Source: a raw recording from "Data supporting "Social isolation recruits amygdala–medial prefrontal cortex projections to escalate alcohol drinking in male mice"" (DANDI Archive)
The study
The authors image neurons of the basolateral amygdala (BLA) or medial prefrontal cortex in male mice, before or during social isolation, in cued drinking and resident-intruder tasks. In prefrontal recordings, BLA terminals are stimulated with light on some trials or days. The collection was made to ask how isolation and this pathway affect alcohol drinking and neural responses to alcohol and social contact.

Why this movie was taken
It is one trial (12 of 30) of a 10% sucrose versus water session, before isolation and without optogenetic stimulation. A freely moving mouse (Cohort13b-M1-2) carries a one-photon miniscope over a GRIN lens in prelimbic cortex; GCaMP7f brightens when a neuron is active. Left: background-filtered fluorescence. Right: each pixel minus its 25th percentile in this clip, a difference and not dF/F. 200 frames, about 0.3 s apart, 0 to 59.7 s, each averaging 3 raw frames. Cue light at 9.8 s, signalling about a minute of access to both bottles; sucrose licks 15.8-34.6 s (136) and 43.4-44.2 s (7); no water licks recorded. Fixed contrast; no motion or bleaching correction by the clip's makers. Scale not recorded; the picture may be rotated or mirrored. The clip was not chosen for its content and may be uneventful.

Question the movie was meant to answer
Does prelimbic fluorescence change around the cue or sucrose licking, and if so, where and when?

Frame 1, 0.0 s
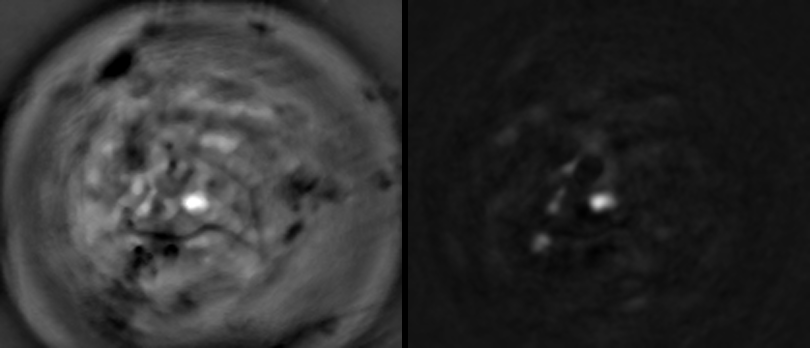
Prelimbic cortex is working here as a sparse ensemble in an awake mouse: nearly ten seconds before the cue, one neuron is strongly active, while a few others, above and just below the dark vessel, carry weaker signals. When a neuron fires, calcium enters through voltage-gated channels and GCaMP7f brightens within a fraction of a second, then dims as calcium is cleared. The indicator itself can be quick, its signal halving in roughly a tenth of a second after a stimulus ends in mouse visual cortex (PMC10060165), but calcium may leave a heavily labelled cell more slowly. Each glow therefore reports spiking now or over the last seconds, probably a burst in the brightest cell. That cell stands far above its own low level for the clip, whereas most of the field sits near its low level, which means little detectable calcium activity rather than proven silence. The branching dark lines are probably blood vessels, whose haemoglobin absorbs light, and out-of-focus neuropil may blend into the somatic signals.

In other work, prelimbic neurons, mostly pyramidal cells restrained by local interneurons, combine input from amygdala, thalamus and hippocampus to link cues with action and reward. This trial asks whether the cue, approach or sucrose licking recruits or suppresses particular cells, with BLA terminals left unstimulated. The activity now cannot be a response to this trial's cue or sucrose; it is ongoing activity, perhaps tied to movement or waiting, against which later changes must be judged.

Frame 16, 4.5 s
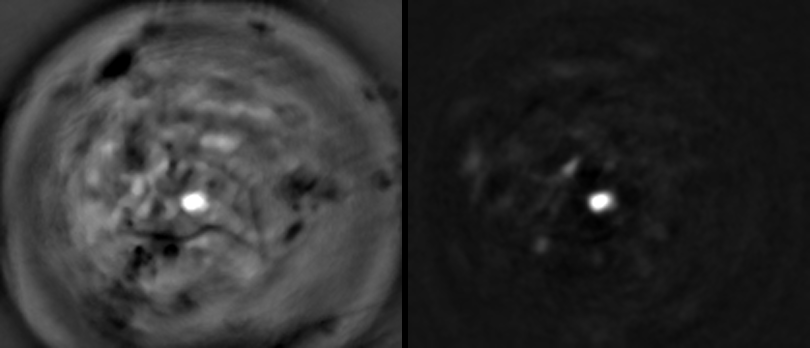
The ensemble is redistributing its activity before any cue, with neighbouring neurons rising and falling on separate schedules. The dominant neuron dims slightly until about 1.8 s, then climbs sharply by 2.4 s, reaching the display limit; its saturated core keeps widening until about 3.9 s and then narrows. The steep climb means renewed spiking, probably repeated for more than a second, though the true peak is hidden. The weak cell just below the vessel brightens briefly at 0.6 s and then fades smoothly with a time constant near 5 s, and a faint source above the vessel also fades, while a small elongated source further up strengthens to about 3.6 s.

So slow a fade far exceeds the indicator's own decay. It could mean spiking that tails off, or calcium that clears slowly from these cells, perhaps because the indicator buffers it, so a lingering glow is a poor guide to continued firing; rises are the safer sign. Opposite changes in nearby sources argue against a field-wide shift in light or focus. They probably reflect different synaptic drive to each cell; local inhibition could contribute, but these frames cannot show it. The strong cell's rise precedes the cue by more than seven seconds, so high activity in it later will not by itself signify a cue or sucrose response.

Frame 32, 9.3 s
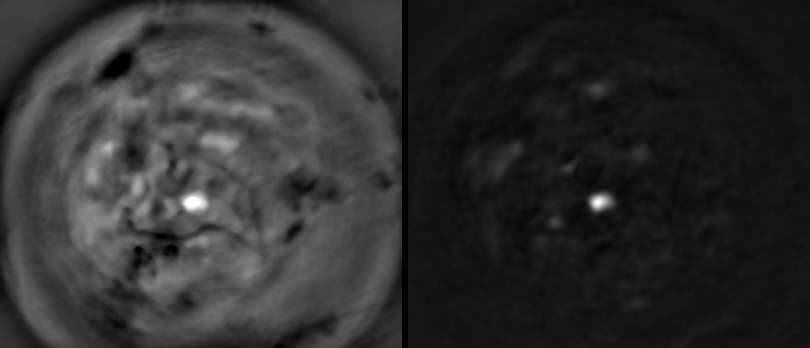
Prelimbic activity is passing from one small group of cells to another while the dominant neuron is driven again, all before the cue at 9.8 s. That neuron's saturated core shrinks by 6.0 s, widens again to a second peak near 6.9 s, and the cell then eases down to 9.3 s. The rebound must come from fresh spiking; the decline after it could be fewer spikes or slow calcium clearance.

The small elongated source above it fades after about 6 s, and the weak cell just below the vessel sinks towards its low level. Meanwhile a source on the left appears at 6.0 s and becomes part of a broader patch by 9.3 s; another, far above the dominant cell, comes on by 7.2-7.5 s and holds, and a third rises to its upper right by 8.4 s. A source far below the vessel rises near 6.9 s and fades over the next two seconds or so. A different small source just above the vessel starts to rise at 9.3 s, still half a second before the cue.

The broad patch may mix several cells or neuropil. This turnover could accompany movement or anticipation, but without behavioural data neither can be assigned, and sources already active now cannot be counted as recruited by the cue.

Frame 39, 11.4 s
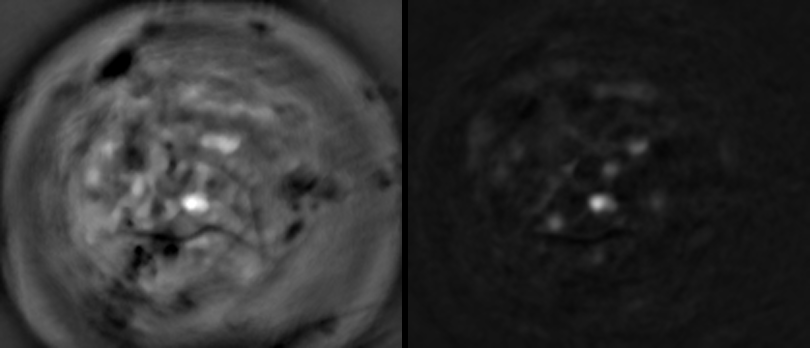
Around the cue, prelimbic cortex adds a few neurons to the active set rather than switching on as a whole, and two sources are candidates for a cue response. A compact source between the dominant neuron and the one to its upper right is absent at 9.9 s, appears at 10.2 s (about 0.4 s after cue onset) and peaks by 10.5-10.8 s. The upper-right neuron, only weakly active beforehand, steps up over the same frames, roughly tripling its signal between 9.9 and 10.5 s. Their matched timing suits a shared burst driven by the cue or by the mouse orienting to it, but one trial cannot exclude coincidence, since pairs of sources also come on this close together without any event.

The small source just above the vessel, a different cell from the weak one that faded below it, starts to rise at 9.3 s and has reached its plateau by 9.9 s, so the cue did not start it. The dominant neuron keeps declining and the left patch fades, so drive is not shared uniformly.

At 11.1-11.4 s, the vessel and thin lines sharpen together in the difference signal as the tissue shifts very slightly; the faint band emerging far above the dominant neuron then may not be spiking.

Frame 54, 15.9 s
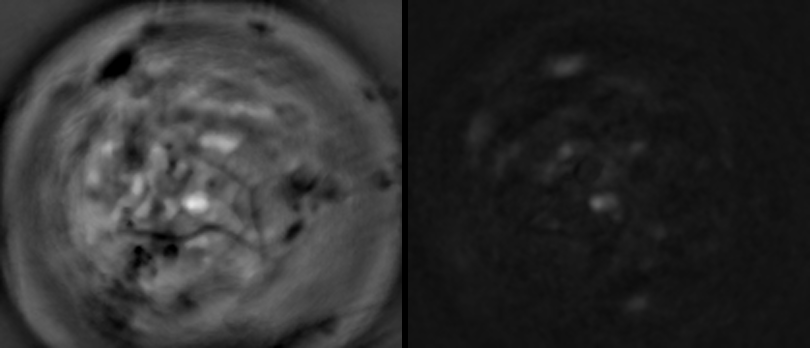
Between cue and first lick, the prelimbic ensemble hands its activity on again, and most cells active near the cue fade. The compact cue candidate weakens from 12.0 s and is nearly gone by 15.9 s; the source just above the vessel fades in parallel, and the upper-right neuron fades to a weak, lingering level. The candidates' responses, if real, were transient bursts that did not last until drinking. The dominant neuron declines smoothly, with a time constant of 5-7 s. The other cells fade almost as slowly, so slow calcium clearance may account for much of this and tapering spiking need not.

Meanwhile a source near the top margin strengthens from 13.2 s, peaks around 14.1 s and persists, while another at the left margin peaks earlier and dims. A small source up and to the left of the field's centre rises weakly at 12.9-13.8 s and holds. These could accompany approach to the bottle, though the broad shapes of the two marginal ones suggest out-of-focus cells or neuropil.

Far below the vessel, the source that rose near 6.9 s returns between 15.0 and 15.6 s, just before licking starts at 15.8 s. Approach or chance could explain it; its earlier rise, before any cue or lick, weakens a link with drinking. Licking has not yet raised fluorescence across the field.

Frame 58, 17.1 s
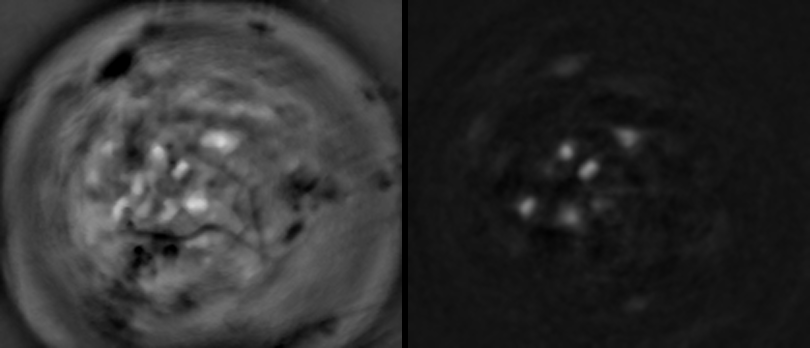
A small prelimbic ensemble switches on together just as drinking begins, the most coordinated recruitment so far. Licking starts at 15.8 s; the upper-left cell, weakly active since about 13 s, climbs again by 16.2 s. Three others, one central, one further left and one just above the vessel, begin at 16.2 s and are clear by 16.5 s, and a source at the upper right joins at 16.8 s. All five strengthen to 17.1 s. GCaMP7f rises faster than this, so the ramp probably reflects calcium accumulating over repeated spikes.

At the same moment the cells left over from before drinking fade faster. The dominant neuron, which had been dimming with a time constant of about 5 s, halves between 15.9 and 17.1 s, and the compact cue candidate, the left patch and the top-margin source also drop more quickly, even those far from the newly bright cells. Spiking that was still propping these cells up may have stopped, perhaps through local inhibition; rat prefrontal neurons likewise raise or lower their firing when licking starts (PMC3622888). A small dip in background could contribute, but it is much smaller than the dominant neuron's loss.

Shared input about sucrose taste, licking movements or reward arrival could recruit this group; one onset cannot separate them. The vessel stays in place, making movement an unlikely explanation for the compact rises.

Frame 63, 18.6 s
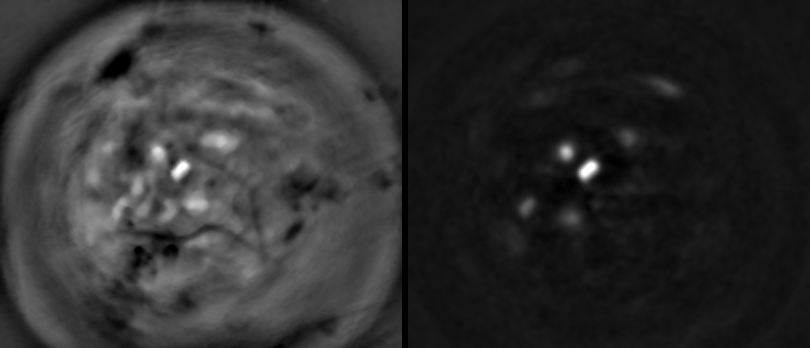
The group recruited at drinking onset is splitting into cells that keep firing and cells that fade. The central neuron climbs at every step from 17.1 s and reaches the display limit by about 18.3 s, so its calcium entry is still outpacing clearance, probably through sustained or accelerating spiking. Its upper-left neighbour brightens by nearly half up to 18.3 s and then levels off, so it too is still firing. The left, near-vessel and upper-right members dim gradually over the same 1.5 s, which fits spiking that has stopped or tapered while calcium clears.

Licks average about seven per second over the whole bout, so a single shared drive following each lick would not readily explain these divergent courses. Some cells may respond mainly to reward arrival or bout onset and others to continued consumption, though differences in each cell's excitability or inhibition could also contribute.

A new elongated source far to the upper right appears at 17.7 s and persists from 18.0 s; its curved shape suggests a cell or neuropil distorted by the lens periphery. The formerly dominant neuron now drops to its low level.

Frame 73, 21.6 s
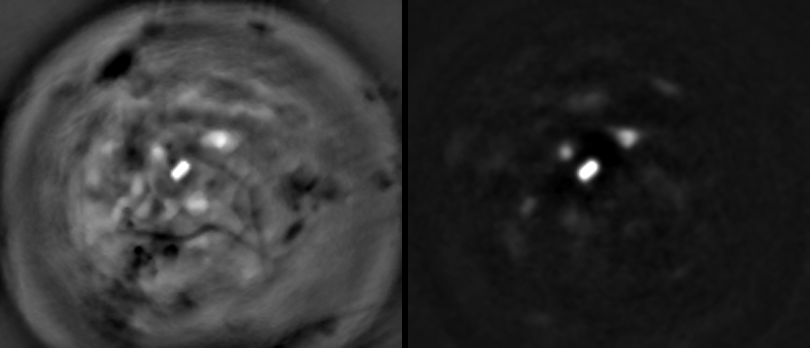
Nearly six seconds into drinking, strong prelimbic activity has narrowed largely to the central neuron, while another member of the onset group is recruited again. The central cell stays at the display limit, and its saturated area about doubles between 18.6 and 20.4 s before starting to narrow. Its calcium therefore goes on rising for roughly four seconds from the start of licking, which needs continued spiking, and the peak falls near 20.4 s although its height is hidden. Its upper-left neighbour, which had levelled off, now declines steadily, and the left and near-vessel cells keep fading with time constants of 4-5 s, as does the elongated source far to the upper right more slowly.

The onset group's upper-right member stays weak until about 20.1 s, brightens by 20.4-20.7 s and climbs sharply by 21.6 s. This second rise suggests a new burst and argues against a response to bout onset alone; changing lick rhythm or internal state could drive it. A broad source above appears by 20.7 s and dims by 21.6 s, probably blurred cells or neuropil.

The dark surround of the central neuron is probably produced by background filtering, so it is not evidence of inhibited neighbours.

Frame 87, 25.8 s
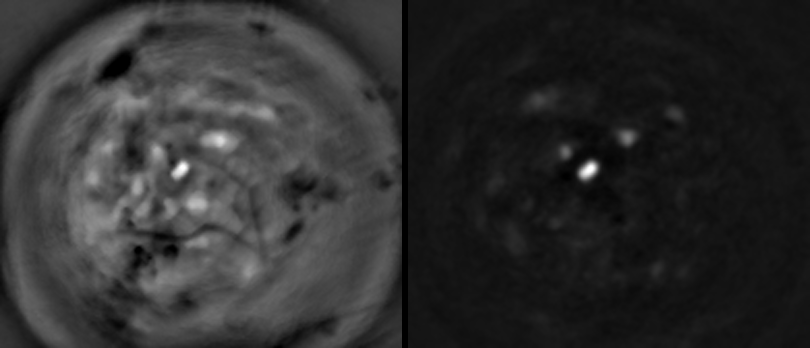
The prelimbic response to drinking is now waning, although the bout continues until 34.6 s. The central neuron stays close to the display limit, but its saturated core, widest near 20.4 s, shrinks throughout. A falling signal means calcium clearance now exceeds entry. The cell may still be firing at a lower rate, but because fades are slow in all these cells, the lingering glow alone does not prove it. The onset group's upper-right member peaks near 22.2 s and then declines over more than three seconds with a time constant of about 6 s, while the upper-left neighbour dims more slowly still and the left member almost disappears. Adaptation, waning novelty or slower licking could explain this decline. Bleaching is less likely, because other sources brighten meanwhile.

A separate source beyond the upper-right member appears by 23.4 s, peaks near 24.0 s and weakens, and a broad upper-left source emerges by 25.2 s, so different cells join mid-bout. The dark surround shrinks as the central cell dims, supporting the filtering explanation.

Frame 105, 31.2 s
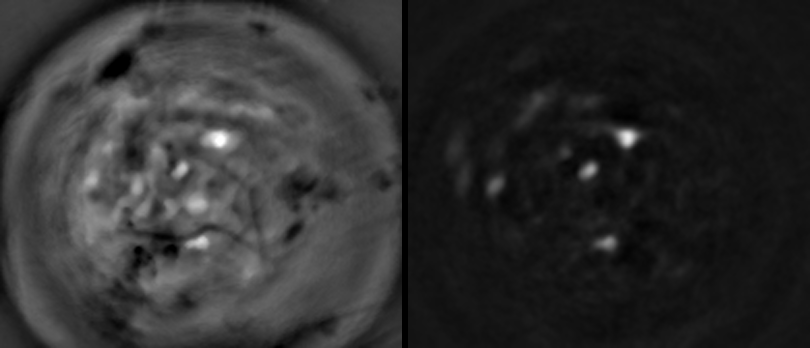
Late in the bout, prelimbic activity moves away from the central neuron and then jumps to two other cells while the mouse is still drinking. The central neuron drops below the display limit and fades with a time constant of about 9 s, roughly twice as slow as the left and near-vessel members faded after their onset bursts. If those show how fast calcium clears, the central cell is probably still firing at a declining rate. Its upper-left neighbour fades about as slowly and is faint by 31.2 s.

A cell on the left, lying further out and higher than the onset group's left member, which stays quiet, appears by 26.7 s, fires again by 29.4 s and then eases. Broad upper sources, probably blurred cells or neuropil, are strongest at 28.2-29.4 s.

Between 30.3 and 31.2 s, the onset group's upper-right member rebounds sharply from a low point, while a cell just below the vessel switches on. A thin streak and dark band beside the former suggest slight movement or filtering, but its compact brightening probably reflects a new burst. Its repeated rises during one bout fit intermittent drive, perhaps from lick rhythm or internal state. Both rises precede the bout's end by over three seconds, so they cannot be responses to stopping.

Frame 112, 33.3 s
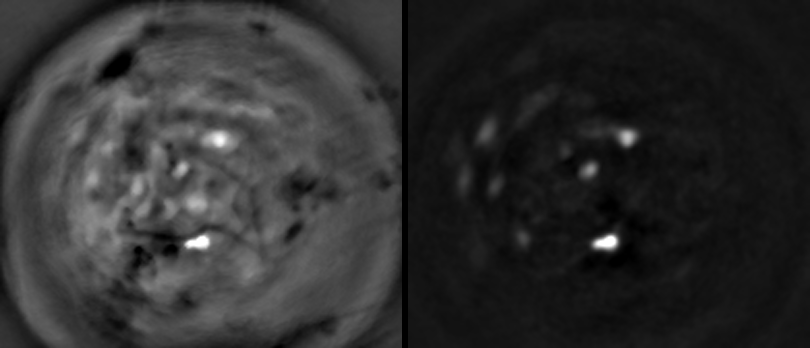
Late in the bout, prelimbic activity concentrates in the cell just below the vessel while most other cells active during drinking taper. That cell climbs at nearly every step from 31.2 s, reaches the display limit by about 32.4 s and stays there, its saturated area widening slightly to 33.3 s. A ramp longer than two seconds needs repeated spiking, with calcium entry outpacing clearance; its peak is hidden.

The onset group's upper-right member holds until about 31.5 s, then declines, so the two cells that rose together soon diverge and need not share a sustained drive. The central and left cells keep fading gradually. Two weak sources join: a blurred one at the upper left by 32.4 s, and a small one near the vessel's left end by 33.0 s.

Because licking continues to 34.6 s, the below-vessel cell may reflect a late phase of drinking or preparation to stop, but coincidence is possible. The deepening dark areas around it are probably filtering, not inhibition.

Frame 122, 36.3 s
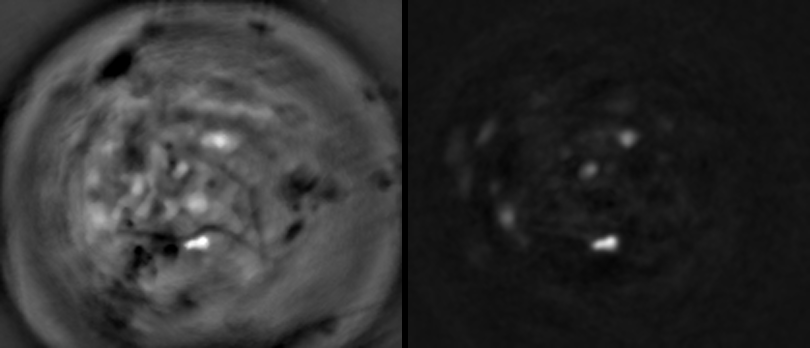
Prelimbic activity passes through the end of the bout without an abrupt change: cells already fading during drinking keep fading after the last lick at 34.6 s. The below-vessel cell stays near the display limit, but its saturated core shrinks from about 33.6 s, so its decline seems to begin before licking stops. Its glow more than 1.5 s afterwards is not evidence of continued firing, because calcium signals here take several seconds to fade. It may be carrying a late-bout state or simply clearing the calcium of a burst that ended before the last licks. The dark area above it fills in as it dims, again supporting filtering over inhibition.

The upper-right, central and left cells fade slowly, and the small source at the vessel's left end is nearly gone by 36.3 s. Just above it, a different source is faint at 35.7 s and clear by 36.3 s, over a second after the last lick. It could reflect disengagement from the spout or movement away, but a single event cannot exclude coincidence. Faint lines along the vessels suggest slight motion, which would not readily produce this compact rise.

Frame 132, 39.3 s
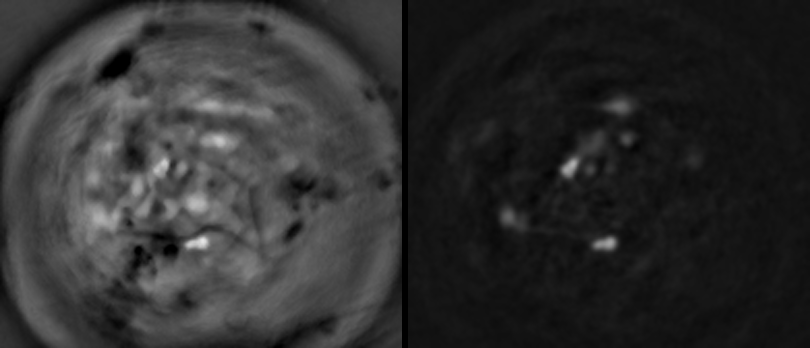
Prelimbic activity keeps turning over after drinking stops, with new sources joining while those carried over from the bout fade. The central neuron's fade quickens: its time constant, steady at 9-10 s during licking, shortens to about 6 s, while the upper-right cell's does not change. Licking may have been sustaining some firing in the central cell that has now ended. The source above the vessel's left end strengthens to about 37.2 s and a weaker neighbour joins it about a second after its own onset; both then decline together, perhaps through overlapping light or related input.

A second recruitment begins beside the central neuron: an elongated source is detectable by 38.4 s and climbs to 39.3 s, suggesting repeated spiking. Its position matches the small elongated source that was active before the cue, so it is not new to the ensemble. A diffuse patch beside it, probably deeper cells or neuropil, peaks near 38.7 s, and another source above the upper-right member brightens at 39.0-39.3 s. These start about four seconds after the last lick and well before the 43.4 s licks, so they probably reflect movement or internal state between bouts rather than licking.

The below-vessel signal dims slowly, revealing two lobes, so it may be two cells active together or one irregular soma.

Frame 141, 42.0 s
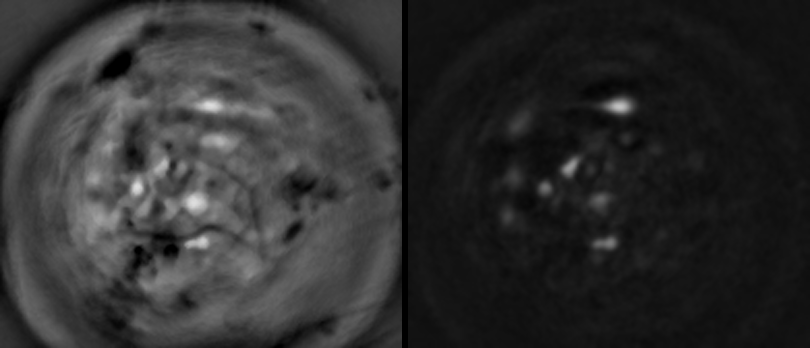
Prelimbic cortex keeps recruiting cells between licking bouts, some of them only one to two seconds before the mouse returns to the sucrose at 43.4 s. The source above the upper-right member dips slightly around 40.2 s, then climbs strongly to 42.0 s, a slow build-up that probably reflects repeated spiking. The elongated source beside the central neuron peaks near 39.3 s, fades to about 41.4 s and partly rebounds by 42.0 s, consistent with a second burst.

A compact cell to its lower left emerges at 41.1 s, brightens sharply by 41.4 s and is still active at 42.0 s, when another source switches on above the vessel. The second is at the position of the neuron that dominated before the cue and had been near its low level since drinking began. The compact cell has a position of its own between the elongated source and the onset group's left member, which stays silent, as does the onset group's near-vessel member. Since these rises precede the next lick, they could reflect approach or preparation, but not sucrose contact; spontaneous activity is equally possible.

Blurred sources strengthen along the left, while the below-vessel, upper-right and vessel-left-end signals keep fading, so activity is again exchanged rather than raised across the field.

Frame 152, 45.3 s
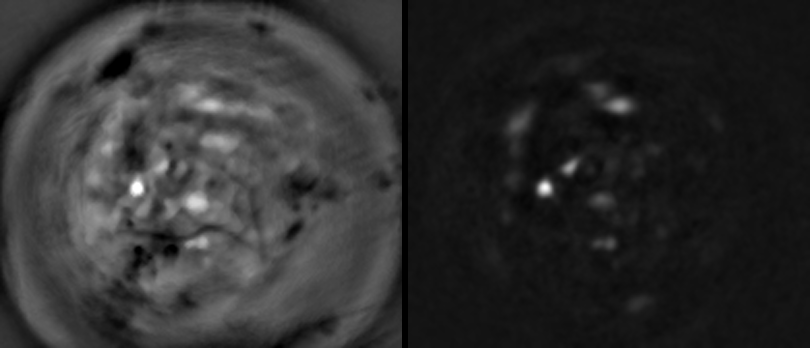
The brief return to sucrose (seven licks, 43.4-44.2 s) does not reproduce the coordinated recruitment seen at the first bout: none of the five cells of that group rises. The elongated cell beside the central neuron and the formerly dominant pre-cue neuron climb sharply by 42.6 s, before any lick, then decline through and after licking, as does the source above the upper-right member. Their bursts thus fit approach or preparation better than sucrose contact, though chance remains possible, and the first two were also active before the cue.

Far below the vessel, a weak source emerges at about 43.2 s, is clearest at 43.8-44.1 s and then fades. It is the cell that rose just before the first bout, so both visits to the spout follow a small rise in it. It also rose near 6.9 s with no cue or lick, however, so at most it is a weak approach candidate.

The compact left cell weakens until about 43.8 s, then climbs from 44.1 s to the display limit by 45.3 s, suggesting renewed spiking that starts as licking ends, around disengagement rather than consumption. A source far above, last seen active before and around the cue, also joins by 45.3 s.

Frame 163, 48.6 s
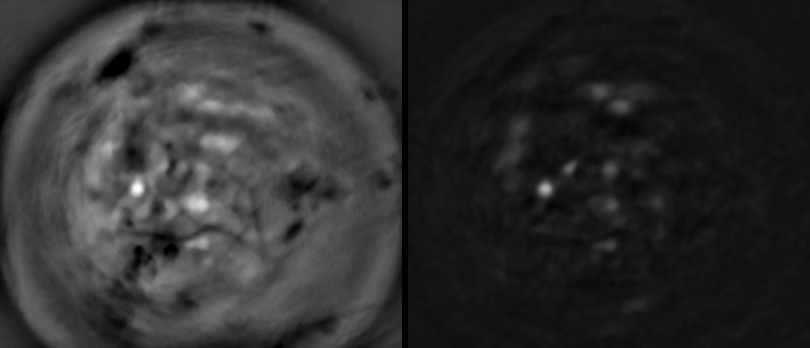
Prelimbic activity is subsiding after the second, brief visit to the sucrose, with modest new recruitment. The compact left cell, bright at 45.3 s, dims steadily to 48.6 s but remains the strongest source. The decline fits spiking that has stopped or slowed while calcium clears gradually, so its post-lick rise was a transient that could mark disengagement, or simply chance. The elongated cell, the formerly dominant neuron and the source far below the vessel fade too. The upper source's left neighbour brightens by about half to 45.9-46.2 s before both weaken.

Against this decline, a small source directly above the formerly dominant neuron is faint at 45.9 s, jumps by 46.2 s and is still present at 48.6 s. Its position is that of the compact source that appeared 0.4 s after the cue. It has now fired two seconds after the last lick with no cue, which weakens the case that it signals the cue itself. Two tiny spots below the vessel flare around 46.5-46.8 s and are largely gone by 48.0 s, consistent with short bursts, and a few weak sources to the right rise with them. Sucrose contact is an unlikely direct trigger; movement or ongoing activity is possible. Fine vessel lines at 48.6 s reflect slight motion, but the gradual fading began earlier.

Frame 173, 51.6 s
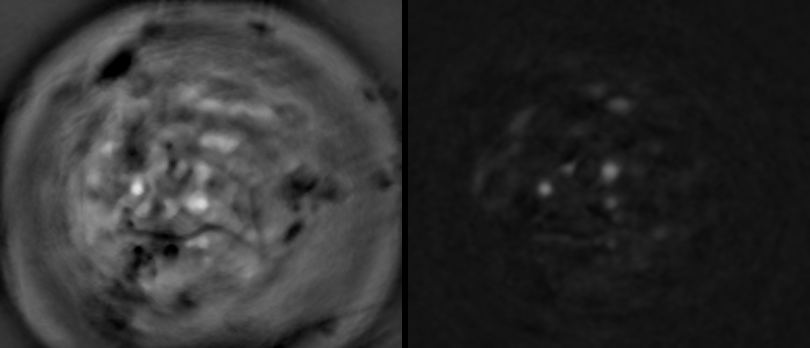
Prelimbic activity keeps subsiding, apart from one new burst in the source directly above the formerly dominant neuron, the same one that had appeared just after the cue. That source, weakly active until 49.8 s, doubles by 50.1 s, peaks near 50.4 s and has lost over a third of its signal by 51.6 s. A rise within about 0.6 s followed by an immediate decline, faster than in most other cells here, fits a brief spike burst followed by calcium clearance. It is larger than the rise after the cue and begins more than five seconds after the last lick, with no recorded water licks, so neither the cue light's onset nor sucrose contact is its direct trigger; movement, internal state or ongoing activity could drive it.

The compact left cell and elongated cell continue their slow fade, while the below-vessel, upper and far-below signals weaken too. The formerly dominant neuron beneath the burst stays weak, so the burst is local. A curved signal strengthens at the left edge from 50.1-50.7 s, probably blurred neuropil or slight motion, since the vessel outline also reappears at 51.6 s.

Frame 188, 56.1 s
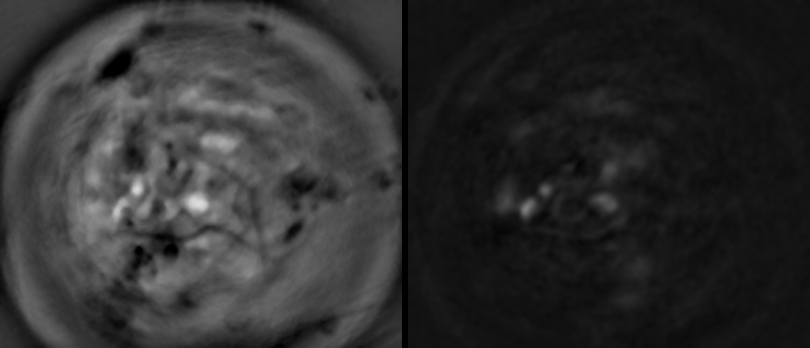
After a quiet stretch, prelimbic cortex recruits a new local group more than ten seconds after the last lick. The earlier sources fade until about 54.0 s. The one directly above the formerly dominant neuron dims with a time constant of about 3 s, quicker than most cells here, so its burst could well have been brief, with calcium clearance setting the fade.

A blurred source at the left, probably deeper cells or neuropil, strengthens by 54.6 s. Between it and the compact left cell, an elongated source emerges by 54.9-55.2 s, peaks near 55.8 s and is still bright at 56.1 s, while the compact cell keeps dimming; neighbours are thus driven independently. This is the position of the onset group's left member, so a cell recruited when drinking began now fires as strongly with no drinking at all. By 56.1 s a broader signal also rises at the formerly dominant neuron, perhaps including a neighbour, with diffuse patches elsewhere.

No licks were recorded nearby, so movement, internal state or ongoing activity are likelier drivers than sucrose contact. Vessel-edge outlines at 56.1 s suggest slight motion, making the faint patches uncertain, but the elongated source had already appeared.

